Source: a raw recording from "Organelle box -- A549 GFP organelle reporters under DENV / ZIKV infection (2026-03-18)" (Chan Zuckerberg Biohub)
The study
Live human A549 lung adenocarcinoma cells, each well carrying one GFP-tagged organelle marker, are imaged every 6 h on a spinning-disk confocal under dengue virus infection, Zika virus infection or no infection (two control wells).

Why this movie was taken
It is one of 9 fields filmed with this marker in the dengue well, C4, as part of a systematic collection; it was not chosen for what it shows and may be uneventful. Left panel: GFP-tagged ATG101, a marker for autophagosome formation sites, as a maximum projection that may not span the cells' whole depth, shown with gamma 0.7; the brightest parts can saturate. Right panel: label-free phase of the same field, one plane, reconstructed from brightfield. No channel reports which cells are infected. There are only 4 frames, at 0, 6, 12 and 18 h after the first; filming began a few hours after virus was added, and the dose is not given. Cells can move, divide or detach unseen between frames. Bleaching, drift and focus are not corrected. Scale 0.353 µm per pixel, each panel about 210 µm wide.

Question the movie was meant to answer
Do the distribution and brightness of the ATG101 reporter, or the shape and number of cells, change over 18 h in a dengue-exposed well, and how do they compare with uninfected and Zika wells?

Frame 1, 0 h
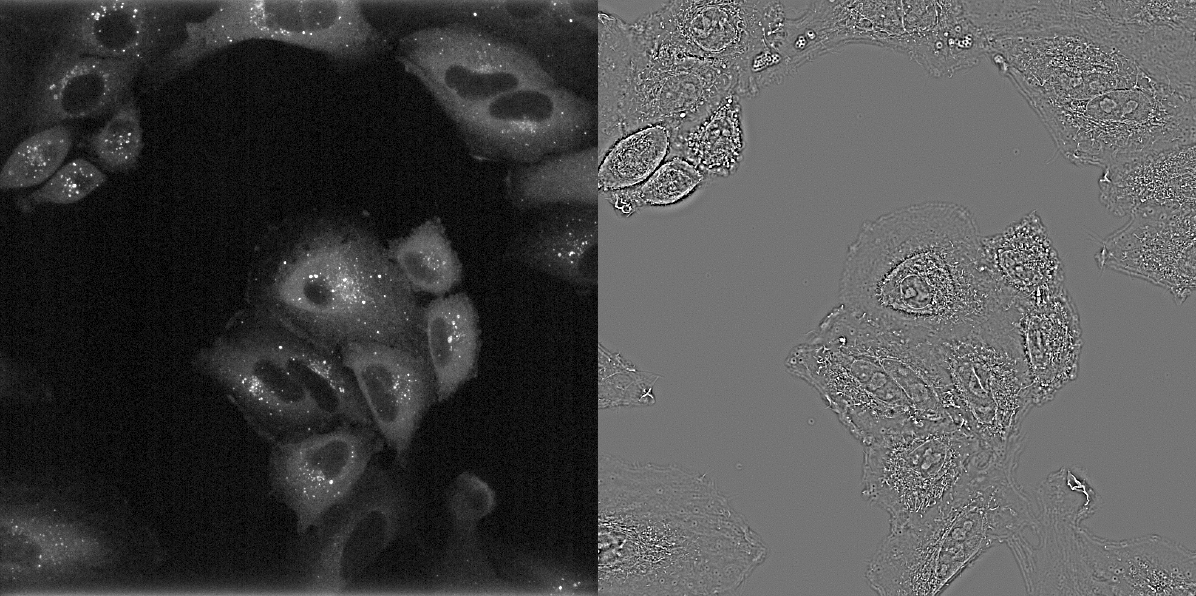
These A549 cells carry GFP-tagged ATG101, which with ULK1, ATG13 and FIP200 forms the complex that starts autophagy. In other cells the complex is largely cytosolic when nutrients are plentiful. When it is activated, it gathers at sites next to the ER, where phagophores form, enclose cargo and mature toward lysosomes, while ATG101 leaves early. Dengue also works on the ER, building replication compartments from its membranes, and published work links it to autophagy and lipid droplet breakdown. The experiment asks whether infection shifts ATG101 between these pools or harms the cells.

Here most reporter is diffuse in the cytoplasm and lower in the nuclei, and nearly every well-labelled cell also holds puncta, often clustered on one side of the nucleus. These may be initiation sites from basal autophagy, but the larger, brightest ones could be reporter aggregates or autofluorescent lysosomes, and a snapshot cannot show flux. Reporter level varies between neighbours, probably from uneven expression and cell thickness.

The cells look healthy: most are flat, with broad lamellae, in islands separated by open substrate, and a few at one edge are compact and thicker. Virus has already been present for hours, so this is not a pre-infection baseline, and infected cells cannot be identified.

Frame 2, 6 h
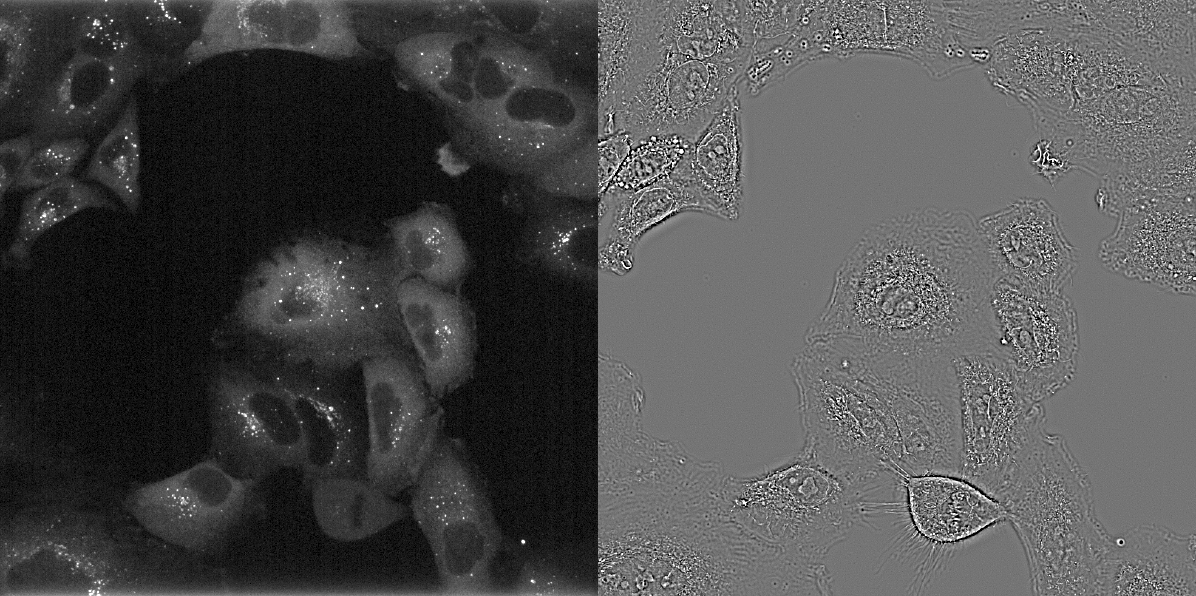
One cell at the lower edge of the central island has entered mitosis. It has rounded up on retraction fibres, and its diffuse ATG101 reporter is excluded from a narrow bar that coincides with a coarse band in phase, most likely the metaphase plate seen edge-on. It shows almost no puncta, while interphase neighbours hold twenty or more. In other mammalian cells, CDK1 represses autophagy initiation during mitosis (PMC7138195), which could explain this, although another study finds that CDK1 acts on ULK1 and ATG13 to promote mitotic autophagy (PMC7282624). Reporter level or dispersal of the puncta could also contribute, and one cell cannot decide.

The interphase cells keep diffuse reporter plus puncta beside the nucleus; the adjacent pair of nuclei still has a cluster on each outer flank. Because ATG13, the partner of ATG101, stays at an initiation site for only about 3 min in other cells (PMC7138195), this shows a stable pattern, not stable structures. At the upper right, one labelled area that held two nuclear profiles now shows about four, from lobing nuclei or overlapping cells.

The cells remain motile and spread, covering roughly 68% of the field, up from 59%. The compact ones have partly spread, so their thickness was probably not early damage. A small, folded labelled body beside another island may be a dying cell or fragment. No general dengue effect is evident.

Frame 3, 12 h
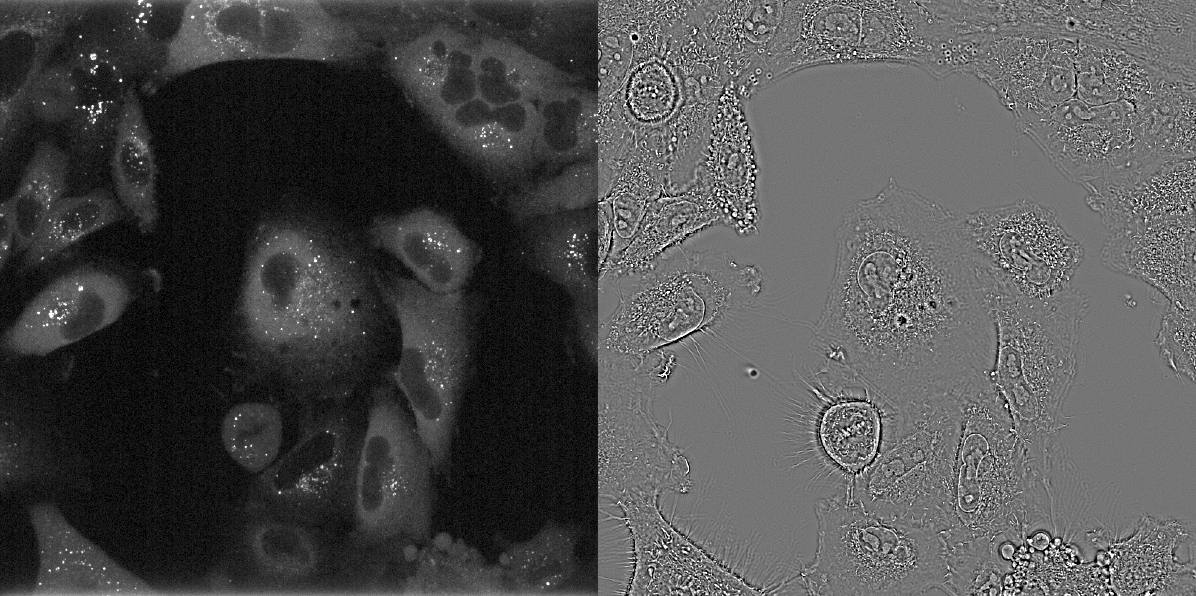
The cells keep moving and spreading into open substrate, two more have rounded up, and another shows surface blebbing. In the central island, one of the adjacent pair has apparently become a round cell on retraction fibres. An irregular reporter-poor band matches a coarse band in phase, so it is probably in mitosis with chromosomes near a metaphase plate, though its identity is uncertain. Unlike the earlier mitotic cell, it retains about a dozen ATG101 puncta. At the upper left, a second round cell, about 17 µm across, has lost the clear nuclear exclusion of the reporter and holds about four; it may also be in mitosis. Rounding therefore does not always remove puncta. Those that remain could be persistent aggregates or long-lived structures rather than new initiation sites, and CDK1 restraint remains untested.

At the lower edge, a cell bears large round blebs containing dim diffuse reporter. Apoptosis or membrane damage could cause this, but so could blebbing after division or background death, and nothing here links it to dengue. The earlier dividing cell cannot be traced confidently.

Most interphase cells still combine diffuse ATG101 with perinuclear puncta. In the upper right cell the reporter-poor lobes contain nucleoli, so they are nuclei rather than vacuoles. An uninfected field holds a similar multinucleate cell, so this form does not require the virus.

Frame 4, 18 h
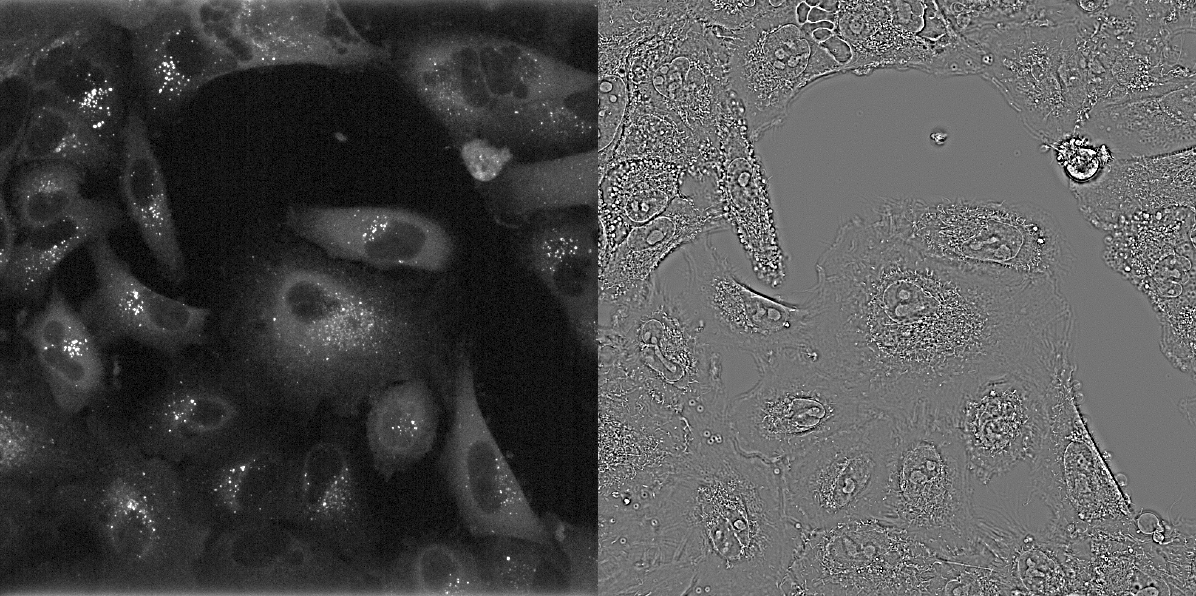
The A549 cells keep moving and spreading, closing the last large opening at the lower left; cells now cover about 86% of the field, up from 78%, and open substrate remains above and to the right of the central island. The round central cell is gone, and several flat, dimly labelled cells now occupy the area. Some could be its daughters, but migration could also have brought them in, so its division remains unproven.

ATG101 still forms puncta beside most nuclei. In the large central cell, fine puncta have drawn together on one flank of the nucleus after being more scattered at 12 h. A fairly tight cluster was also there at 6 h, and the summed brightness of its puncta has not clearly risen, so gathering of existing structures or a change of focus fits better than a burst of initiation. On the left, more cells with tight, bright perinuclear clusters are now in view, which raises the share of reporter in puncta from about 4 to 5% while puncta per covered area stay within their earlier range. The clusters could reflect more initiation, lasting aggregates or cells with a different reporter level, and a field-wide autophagy response is not evident.

Beside the multinucleate cell, a refractile, brightly labelled body is probably a shrunken dying cell, while the earlier blebbing cell is no longer recognisable. At the upper edge, sharply bounded clear compartments have appeared beside a cell that still shows its two nuclei. They exclude the reporter and show no evident nucleoli, so they are vacuoles or gaps between overlapping cells rather than nuclear fragments. Over 18 h, this field shows scattered injury without widespread cell loss, and nothing in it ties that injury to dengue.

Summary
ATG101 works with ULK1, ATG13 and FIP200 to start autophagy. In other cells, activation gathers this complex from the cytosol onto sites beside the ER, where phagophores form. At 0 h these A549 cells already held both a diffuse cytoplasmic pool and puncta, often clustered on one side of the nucleus, and most interphase cells kept that pattern through 18 h. With 6 h between frames, this shows a stable distribution, not stable structures or a measured autophagic flux. The cells also kept migrating, spreading and entering division: one was probably in metaphase at 6 h, almost without puncta, and of two round cells at 12 h, one, probably mitotic, kept about a dozen puncta and the other about four. Coverage of the field rose steadily, roughly 59, 68, 78 and 86%, closing the substrate below the central island by 12 h and at the lower left by 18 h. Injury stayed scattered: a small labelled body at 6 h, a blebbing cell at 12 h and a shrunken, probably dying cell at 18 h.

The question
The movie answers partly. Mean reporter brightness over the covered area stayed within about 10%, and puncta per covered area did not rise (about 13 to 16 per 1000 µm²). The share of reporter in puncta was about 4% through 12 h and 5% at 18 h, mainly because more cells with bright clusters lay on the left; bleaching and focus are uncorrected. Cell shape changed with spreading, migration and rounding, and cells covered more of the field through spreading, division, immigration or a mixture. In five other fields, two from the same dengue well, two uninfected and one Zika, coverage also rose. The share in puncta rose in one of the other two dengue fields and stayed flat or fell slightly in the uninfected and Zika fields. Reporter level and puncta already differed between fields at 0 h, and the larger changes in dengue fields are small and come from a single well. Mitosis, blebbing and multinucleate cells also occur without virus. Infected cells cannot be identified, so no dengue effect is established, and a small one is not excluded.

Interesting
First, rounded cells differ in puncta (6 and 12 h). Other fields show the same spread: an uninfected anaphase cell keeps about a dozen, while another round cell there has almost none. ATG101 assemblies might disperse at a particular stage, or some puncta might be persistent aggregates; since two metaphase-like cells here differ, stage alone may not explain it. Confidence is low; imaging every few minutes with a DNA dye, and with FIP200 and WIPI2 staining, would test this.

Second, the cell at the upper right shows two nuclei at 0 h, one of them lobed, but about four profiles at 6 h and many lobes at 12 and 18 h. Nucleoli inside the lobes at 12 h mark them as nuclei. A similar multinucleate cell in an uninfected field rearranges its nuclei over the same 18 h, so virus is not needed. Lobing, abnormal chromosome division or overlapping cells remain possible. DNA and lamin labels with z-stacks would help.

Third, the large central cell has round reporter-free spots in its cytoplasm at 12 h, matched by dense spots in phase. They could be lipid droplets, which dengue depletes through autophagy in other cells (PMC3185800), or vacuoles. Confidence is low; lipid and lysosome dyes plus viral NS3 staining would distinguish these.

